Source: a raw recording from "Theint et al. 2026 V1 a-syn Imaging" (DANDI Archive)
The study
Lewy body dementias involve alpha-synuclein aggregates in cortical neurons and impaired visual perception. The authors injected primary visual cortex (V1) of Thy1-jRGECO1a mice with alpha-synuclein pre-formed fibrils, which seed aggregates, or a control solution, then imaged the awake mice through a cranial window over the following months.

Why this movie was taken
It is one of many recordings collected to compare spontaneous and visually evoked activity; it was not chosen for what it shows and may be uneventful. Male mouse 122, awake and head-fixed, faces a black screen 7 months after injection; whether it got fibrils or control is not stated. Two-photon, single plane 100 µm deep in V1. Left: jRGECO1a fluorescence, brighter when neurons and their processes fire; it does not report aggregates. Right: same field, rise above each pixel's 30th percentile in this clip (0% black, +60% white); faint flickering grain is photon noise. No stimulus. 150 frames, 0.4 s apart (4 raw frames averaged at 10 Hz), 0 to 59.6 s, an excerpt of a 3000-frame recording. Pixels 1.1 µm; each panel about 410 µm wide. Rigidly aligned and smoothed; motion in depth and bleaching are uncorrected. No structures are labelled.

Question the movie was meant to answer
What spontaneous activity, if any, occurs in this field, where and when?

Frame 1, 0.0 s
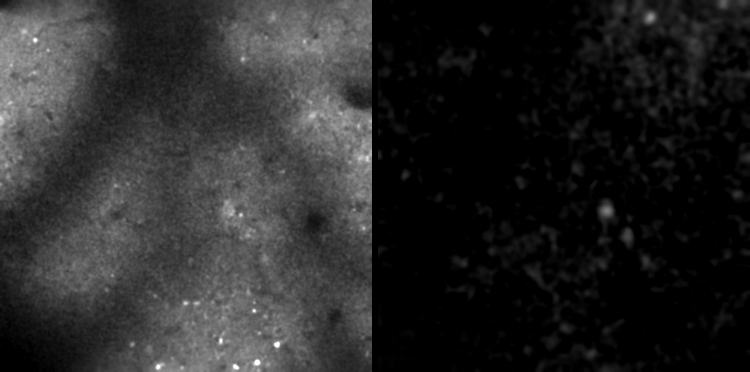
Layer 1 to upper layer 2/3 of V1 is in view: a felt of dendrites, axons and synapses, with superficial pyramidal somata probably lying within it. Thy1 drives jRGECO1a mainly in excitatory neurons. When they spike, voltage-gated channels admit calcium, which brightens the sensor quickly. In V1 of lightly anaesthetised Thy1-jRGECO1a mice the somatic signal then halved in only about 110 to 180 ms (PMC6181368), so one 0.4 s frame can lose most of the signal of the frame before. On a black screen, activity should come mostly from recurrent cortical input and arousal or running rather than visual drive. The recording asks how much of this activity exists, and where, in a cortex that may or may not carry seeded alpha-synuclein aggregates.

The broad dark bands are probably shadows of pial vessels, which absorb light and hide activity beneath them; the small dark holes may be vessels in cross-section or unlabelled cell bodies. The static bright puncta cannot be read as active. They may be sensor accumulated in lysosomes, which is known in these mice (PMC6181368), or lipofuscin.

The network is mostly quiet at this moment. Two neighbouring soma-sized spots near the centre are moderately above baseline, the larger matching a bright patch in the raw image, so a few cells have probably just fired. A third spot lies in the upper neuropil, where a faint diffuse rise on the right could be shared local input.

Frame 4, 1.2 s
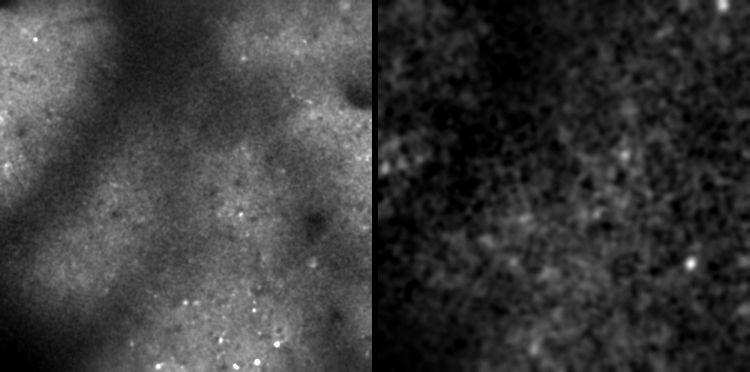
Activity shifts from a few isolated cells to a weak rise shared by much of the neuropil. The larger of the two central cells stays raised at 0.4 s but is back near background by 0.8 s, while its neighbour fades more slowly, as expected when a brief burst ends and calcium is cleared. From 0.8 s the felt of dendrites and axons brightens, first toward the right side, then across most of the field by 1.2 s. Bleaching cannot produce this increase; many weakly active synapses and processes, perhaps recruited by arousal or movement, could.

At 1.2 s a compact, probably somatic spot appears below the large dark hole on the right, also visible in the raw fluorescence, and another at the upper right edge. These stand well above the neuropil and may be newly firing cells. However, a small shift in depth as the mouse moves could also swap which cells are in focus and alter background, so their decay will be informative.

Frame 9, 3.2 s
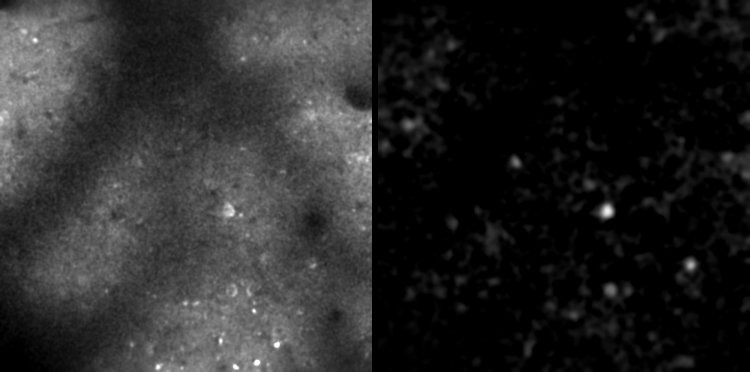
A shared burst of activity probably passes through the local network here, leaving a few strongly active neurons behind. The neuropil dips at 1.6 s, rises again and peaks at 2.4 s, mainly in the centre and lower field, as expected if recurrent input drives many synapses and dendrites together. The central neuron brightens from 2.0 s and stays high through 3.2 s, outlasting the neuropil rise; its soma also stands out in the raw fluorescence, so it probably fired several spikes. The cell below the right-hand dark hole remains raised for 2 s, many times the half-decay of this sensor, which suggests repeated firing and not one brief event.

By 3.2 s the neuropil is near baseline almost everywhere, while two neighbouring lower cells show as rings, consistent with sensor excluded from the nucleus. A fall of this size within 0.4 s is possible for so fast a sensor if the common input stops. However, the static bright structures have lost part of their earlier pattern since about 1.2 s, and a punctum beside the central cell has dimmed. The plane has therefore probably shifted in depth, which may add to the neuropil changes and reveal cells that were out of focus before.

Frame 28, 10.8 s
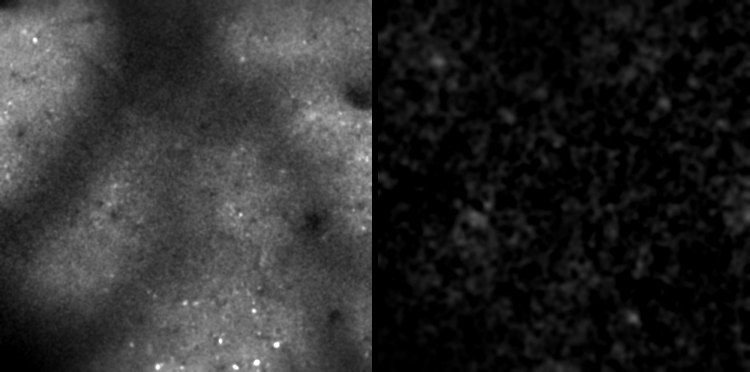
The active neurons fall silent one by one, and the network returns to weak, shared fluctuations. The cell below the right-hand dark hole and the lower pair are near baseline by 4.4 s, while the central neuron is only dimmer and a neighbour is moderately raised; both are gone by 5.6 s. A cell in the left-hand neuropil is weakly raised at 4.8 and 5.2 s. These staggered endings fit separate bursts followed by calcium clearance. However, the static bright structures regain their first pattern by about 4.8 s, just as the central soma fades. The tissue has therefore probably moved in depth and returned, so the earlier inference of repeated firing is less secure.

The neuropil rises broadly at 5.6 s, sinks to a low at 7.6 s, and is weakly raised again at 9.6 s, most at the upper left. Low-level recurrent or arousal-linked input could do this. The central neuron brightens again alone at 8.8 s and is weaker at 9.2 s, while most neuropil is near baseline, so it probably fires briefly with the plane back in place. At 10.8 s a patch in the left-hand neuropil and a lower cell-sized spot stand only slightly above the background, too weak to call firing yet.

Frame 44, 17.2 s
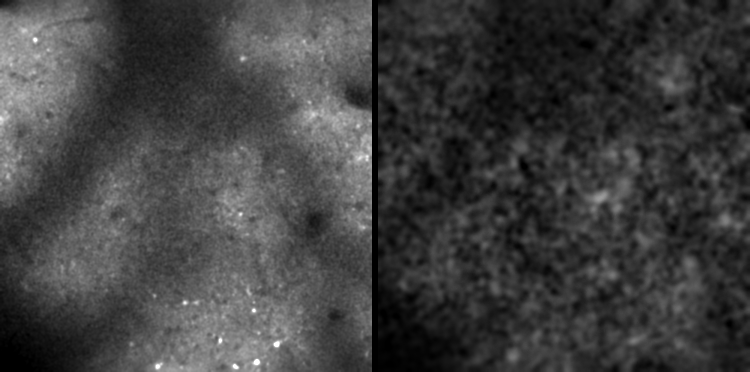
The network stays sparse for about 5 s, then the neuropil brightens across almost the whole field. A weak shared rise peaks at 11.6 s, with a few small spots, and is gone by 12.8 s, which opens about a second of quiet. From 14.0 to 14.8 s a soma beside the central punctum, in the same place as the central neuron, is raised in both the raw fluorescence and the activity map, while the neuropil stays low. That cell probably fired a short burst; it has faded by 15.2 s. A cell at the upper right edge is raised over the same second. The spots at 10.8 s did not develop into sustained firing.

Between 16.0 and 17.2 s the felt of dendrites and axons climbs step by step to about 12% above baseline, nearly evenly across the field and slightly more at the centre and lower right. No single soma clearly dominates. The static puncta and the vessel-like line at the upper left keep their pattern while the neuropil climbs, so a depth shift is not evident. Shared synaptic input is the likelier source; in awake mouse cortex such rises often accompany running or arousal, neither of which is recorded here.

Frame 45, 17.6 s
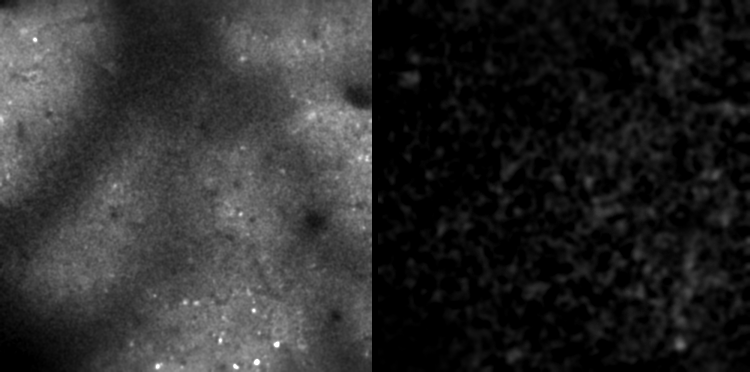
The shared neuropil rise collapses within 0.4 s, from about 12% to about 2% above baseline, with a weak remainder around the centre and along the right side. Dendrites and axons have probably lost their common input. In V1 of Thy1-jRGECO1a mice the somatic signal halves in roughly 110 to 180 ms (PMC6181368), so clearance alone can account for a fall of this size once the input stops.

The static puncta and the fine structure of the tissue match those of the previous frame as well as any two ordinary frames do, and the dark line at the upper left is still there, only slightly fainter. A movement in depth large enough to dim the whole field should have disturbed this pattern, so the rise at 16.0 to 17.2 s and its loss were probably mainly neuronal.

The raised central spot is almost gone. Small spots at the upper left and lower right stand slightly above background, too faint and brief to call firing.

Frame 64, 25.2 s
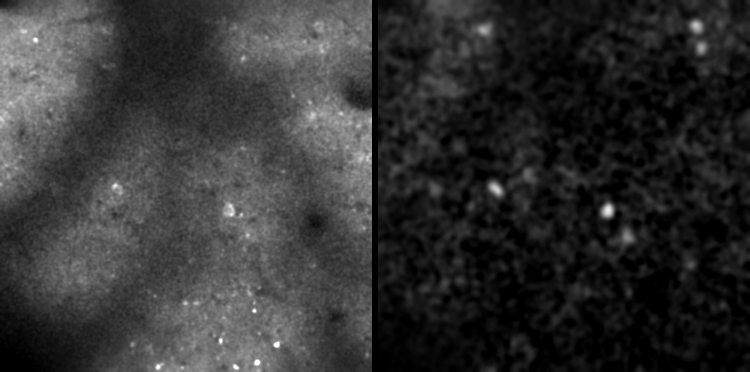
Several separated neurons become bright almost together, the clearest multi-cell event since the burst near 3 s. The network is quietest at 18.0 to 18.4 s, when the neuropil falls about 7% below baseline everywhere, so a low shared signal was still present in ordinary quiet frames. Two broad neuropil rises follow, peaking at 21.2 and 23.6 s, without strong somata, so this input, if that is what it was, recruited few cells here.

The central neuron and a cell in the left-hand neuropil light up first, at 24.8 s, in both fluorescence and activity map, with a weaker spot below the central neuron. At 25.2 s they remain bright, and an upper right pair and an upper left spot join them, while most neuropil stays low. The first two cells are as bright as any seen so far, and this staggered start within 0.4 s fits sparse recruitment by shared input.

However, the central punctum has dimmed as the soma appears, and the fine structure changes slightly at 24.8 s. A small depth shift may help reveal these cells, though much less than near 3 s. Locomotion or arousal could cause both movement and firing.

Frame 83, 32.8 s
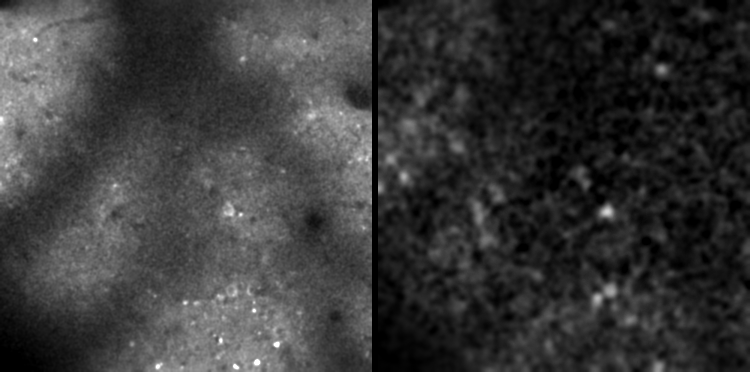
The central neuron is probably firing in repeated short bursts, and the cells active with it change each time. The group seen at 25.2 s is almost gone by 26.4 s, its upper left member fading last. The central neuron is raised again at 28.8 s while the neuropil is quiet, at 30.4 to 30.8 s during and after a broad neuropil rise, and most strongly at 32.4 to 32.8 s, with a near-complete gap at 31.6 s. Each time the soma sits in the same place. The left-hand cell of 25.2 s joins weakly at 28.8 and 30.4 s and exceeds the central neuron at 32.0 s.

A different neuron, in the upper left neuropil, gives one of the clearest responses: it appears at 30.8 s, peaks at 31.2 s about 50% above its surroundings, is weaker at 31.6 s and almost gone by 32.0 s. It outlasts the neuropil rise and peaks as the central neuron dims, so the two fire on different schedules. A spot at the left edge near 27.6 s is less secure.

At 32.4 to 32.8 s two lower cells appear, probably the pair seen near 3 s, with scattered spots in the left neuropil. The static puncta keep their pattern and the central punctum is clearly visible, which strengthens the case that the central neuron really fires.

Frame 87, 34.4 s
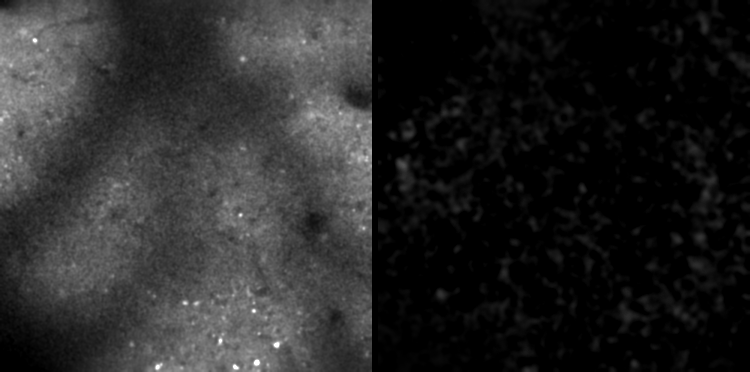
The active neurons stop firing and their calcium clears within about a second, returning the network to baseline. The central neuron dims at 33.2 s and reaches background by 33.6 s while its neighbouring punctum stays visible. The signal roughly halves per 0.4 s frame, slower than this fast sensor allows, so a few late spikes probably prolong the burst. The lower pair and the left neuropil spots also fade mostly by 33.2 s, and the upper right spot disappears by then.

A diffuse neuropil signal persists through 34.0 s, when it is strongest on the left and a soma-sized patch appears there. The patch has become a faint partial ring by 34.4 s, too weak to call firing.

Between 34.0 and 34.4 s the neuropil drops to baseline almost everywhere, by the largest amount at the upper left, where it had been highest. The static puncta and fine structure do not change with this fall, so a depth shift is not needed to explain it. Loss of shared input followed by rapid clearance is the simpler reading.

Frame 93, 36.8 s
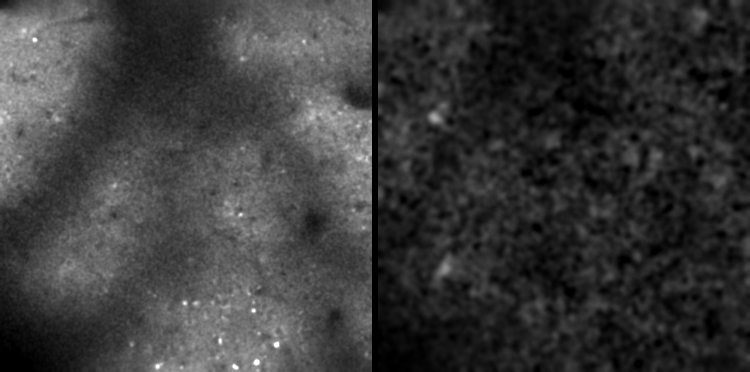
Two or three separate neurons in the left-hand neuropil probably fire while most of the network stays quiet, so activity again passes to different cells as the central neuron falls silent. The upper one lies exactly where a neuron fired at 30.8 to 31.6 s, so it is probably the same cell. It appears at 34.8 s as a compact, soma-sized spot, also visible in the raw fluorescence, and stays raised for 2 s. Because it persists at 36.0 s, when nearly everything else falls below baseline, it does not simply follow the field-wide background. A sensor that halves in about 0.15 s needs repeated firing to stay up this long, and the static structures show no lasting change in focus.

Lower down, one spot is raised at 35.6 s and another at 36.4 s, centred about 10 µm away; at 36.8 s a weaker, elongated signal spans both positions. These are probably two neighbouring cells, or a soma and its process, because the tissue itself moves sideways by less than a micrometre.

At 36.8 s the neuropil brightens within 0.4 s across nearly the whole field, while the puncta stay as they were. Shared synaptic input, perhaps with arousal, is the likelier cause; how it decays will help.

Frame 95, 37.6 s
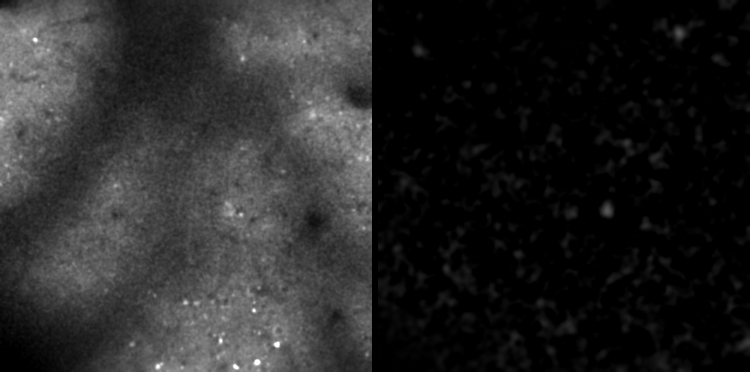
The central neuron probably fires again as the two left-hand sites drop out, so activity passes to another small set of cells. It appears beside the static punctum at 37.2 s and stays raised at 37.6 s, in both the raw fluorescence and the activity map, while the surrounding neuropil falls to baseline or below. Because it does not follow the background and the punctum remains visible, a renewed burst is the likeliest reading.

The left-hand cells fade within 0.4 s, the upper to a faint elongated patch and the lower almost into background, even though the neuropil is still raised. With a half-decay of about 0.15 s this is ordinary clearance once firing stops, so it does not count against repeated firing in the upper cell before.

The shared neuropil rise lasts only through 37.2 s, then collapses almost everywhere in one step. The puncta and fine structure stay within their ordinary frame-to-frame variation, so this square-edged course does not require motion. A brief common input lasting roughly a second, followed by fast clearance, would look the same. Weak spots at the upper left and upper right remain uncertain.

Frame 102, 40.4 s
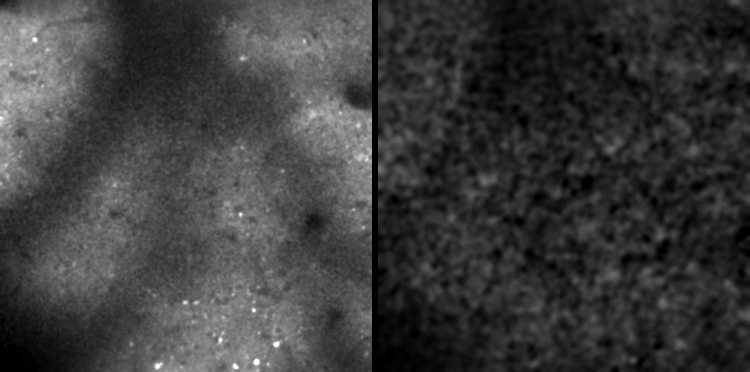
The central neuron finishes its burst, and the network then shows field-wide neuropil swings with only a small pair of cells on the right. The neuron is faint at 38.0 and 38.4 s and has no distinct signal by 39.2 s, while its neighbouring punctum stays visible. A tail of about a second is long for this sensor, so a few scattered spikes probably continue.

From 38.8 to 39.2 s the dendrites and axons rise weakly, more on the right, and two compact spots near the right edge are raised in both frames, one fading as the other strengthens. They may be cells recruited by the same input; a smaller spot on the left is less clear. All of this is gone at 39.6 s, when almost the whole field is about 7% below baseline. The fall is steep even for jRGECO1a, but the static structures match the previous frame unusually well, so motion in depth is an unlikely cause. The shared input has probably stopped almost completely.

The neuropil rises again, first on the right and below at 40.0 s, then nearly everywhere at 40.4 s. The vessel-like line at the upper left and the puncta do not change, so shared recurrent or arousal-linked input is the better explanation.

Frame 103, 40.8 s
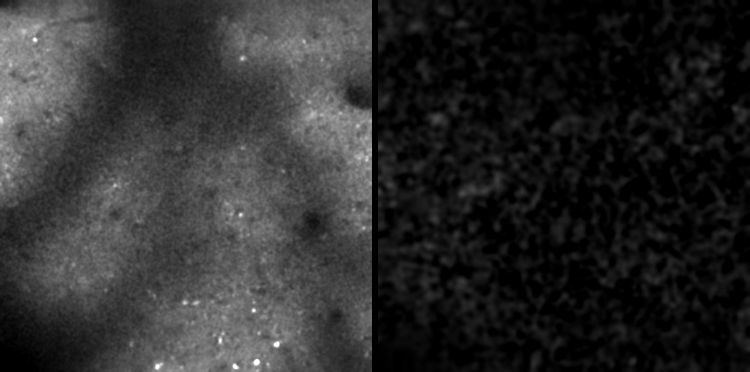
The shared neuropil rise is brief and loses most of its size within 0.4 s, leaving no clear group of active neurons. Dendrites and axons fall from about 10% to 2 or 3% above baseline, with slightly more remaining on the left. The central neuron stays silent, although its neighbouring punctum is still visible.

A drop of roughly three-quarters in 0.4 s is about what fast jRGECO1a clearance predicts after synaptic input stops. The puncta and fine structure do not change beyond their ordinary variation, so there is no need to invoke tissue motion. The remaining patches are too faint to call firing; they are probably calcium still clearing.

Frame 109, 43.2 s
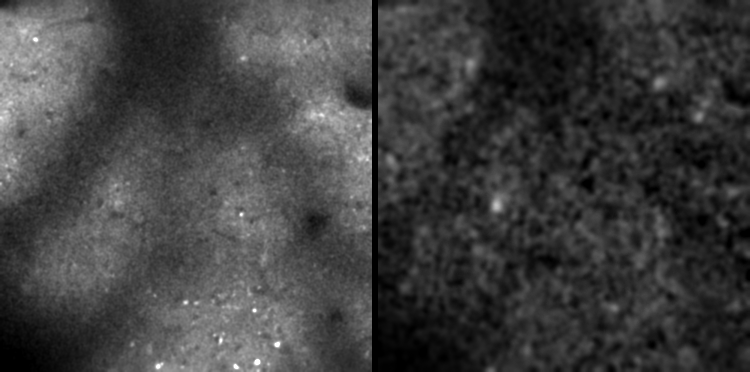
The network reaches a quiet point at 41.2 s, then a neuropil rise builds over about two seconds and spreads from right to left as a few scattered cells brighten briefly. The best candidate for real firing is an upper right cell: it is faint at 42.4 s, clearly raised at 42.8 s and weaker but still present at 43.2 s, a rise and decay that fit a short burst. A left-hand cell strengthens from 42.0 to 42.4 s but is gone by 42.8 s, and a spot between the central punctum and the dark hole to its right peaks for one frame at 42.4 s. This sensor is fast enough for such short signals, but one frame alone cannot secure them. The bright left-hand spot at 43.2 s lies about 25 µm from the earlier one and is probably another cell.

The neuropil brightens on the right first: at 42.8 s it is up about 9% there and 3 to 6% on the left. By 43.2 s the left has overtaken it and the upper left is among the brightest areas. Synaptic input recruited in sequence across the cortex could produce this. The puncta and fine structure show no matching change, and the central neuron stays silent.

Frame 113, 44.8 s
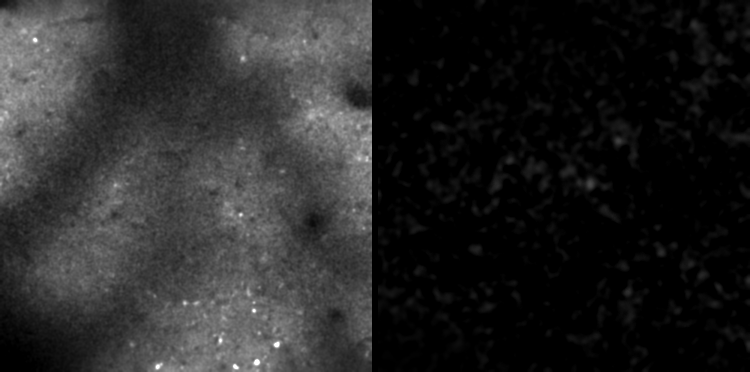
The neuropil wave completes its passage to the left, and the network shows one plausible brief cell response before the shared signal collapses. At 43.6 s dendrites and axons in the left half are 16 to 21% above baseline and those on the right about 9 to 13%; at 44.0 s the right is almost back to baseline while the left is still raised. Both rise again at 44.4 s, the left more, and fall to baseline by 44.8 s. Because the right led the rise and is first to fade, input moving across this patch of V1 fits better than one common switch.

This sensor halves in about 0.15 s, so it can follow ups and downs of 0.4 s. The central punctum and the rim of the large dark hole at the right edge are unchanged at 44.8 s. A small sideways shift accompanies the final drop, but it is well under a micrometre and cannot explain a loss across the field.

The best candidate for firing lies at the left edge of the neuropil: a compact spot is faint at 43.2 s, clear at 43.6 s, weaker at 44.0 s and only a diffuse patch by 44.4 s, as expected after a few spikes. The left-hand spot of 43.2 s is gone by 43.6 s, so it was at most a very brief response. The central neuron remains silent.

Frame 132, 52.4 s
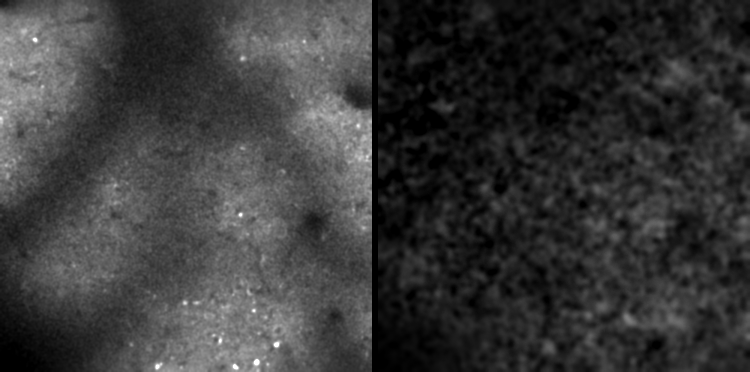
The central neuron probably fires again after about 8 s of silence, and the network then passes from sparse firing to a shared neuropil rise. Signal is low at 46.0 s, but from 46.8 to 47.6 s this neuron stands out in fluorescence and activity map while its neighbouring punctum stays visible, which favours real firing, although several other puncta dim slightly at 47.2 s. A cell below and to its left and another at the upper right edge also brighten for two frames or more. All are gone by 48.8 s. Since the sensor halves in about 0.15 s, each must have fired over several hundred milliseconds.

The neuropil stays weak through 51.2 s. At 52.0 s a left-hand soma, the same one that flashed at 43.2 s, brightens briefly. At 52.4 s the neuropil brightens widely, most on the right and below and least at the upper left. Many dendrites and axons may share recurrent or arousal-linked input, since bleaching cannot raise signal. The area around the right-hand dark hole, probably a vessel, brightens less, as expected if the rise comes from neural tissue. The static structures keep their pattern through this step, so a depth shift is unlikely.

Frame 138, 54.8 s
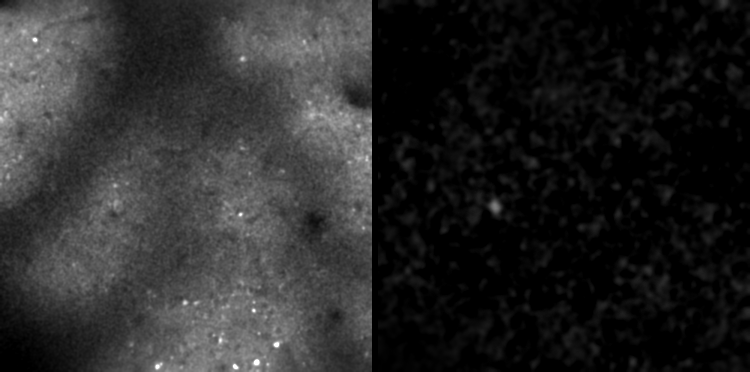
One neuron in the left-hand neuropil fires what is probably a sustained burst of spikes, the strongest single-cell calcium transient so far. Its soma, beside a small dark hole, lies exactly where a cell flashed at 43.2 and 52.0 s, so it is probably the same neuron, and those brief signals now look like real firing. It stands about 15% above the surrounding neuropil at 53.6 s, 70% at 54.0 s, 50% at 54.4 s and 30% at 54.8 s. This decay is slower than the sensor's own clearance, with a half-decay of about 0.15 s, so spiking probably continues at a falling rate after the peak. The central punctum and upper left vessel-like line stay clear throughout, and the cell outlasts the surrounding neuropil, so a focus shift is unlikely. Its short extension toward the centre may be a proximal dendrite.

The neuropil rise of 52.4 s fades over about 0.8 s, lasting longest on the right, which fits declining synaptic input. A second rise of similar size, strongest on the left around the active cell, peaks at 54.0 s and is gone by 54.8 s. Cell-sized spots at the upper right edge and, slightly later, beneath it each fade over two frames, so they may be smaller responses. The central neuron stays silent.

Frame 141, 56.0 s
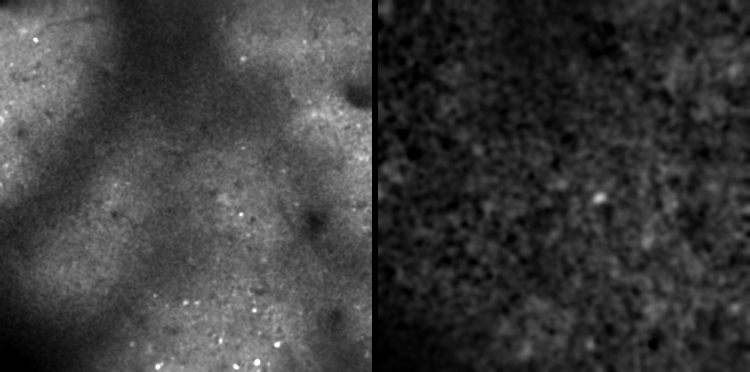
The cells that are active near the centre change quickly while the left-hand neuron finishes its calcium transient. That neuron is still about 30% above its surroundings at 55.2 s, no lower than at 54.8 s, and nearly gone by 55.6 s. Such a shoulder more than a second after the 54.0 s peak is far longer than the sensor's half-decay of about 0.15 s, so the neuron probably fired again before falling silent.

At 55.2 s two adjoining soma-sized patches brighten just left of the central punctum, then vanish within 0.4 s. The sensor is fast enough for this after one or a few spikes, but a single weak frame leaves their firing uncertain. An upper right spot at 55.6 s is similarly brief.

By 56.0 s a different, compact spot stands out above and to the left of the punctum, also in the raw fluorescence. It is probably a newly firing cell, distinct from the central neuron, whose soma lies about 17 µm away. The neuropil brightens with it, mainly on the right and below, after a weaker rise from 55.2 s. This stepwise build could be shared synaptic input, and the punctum and other static structures stay as they were.

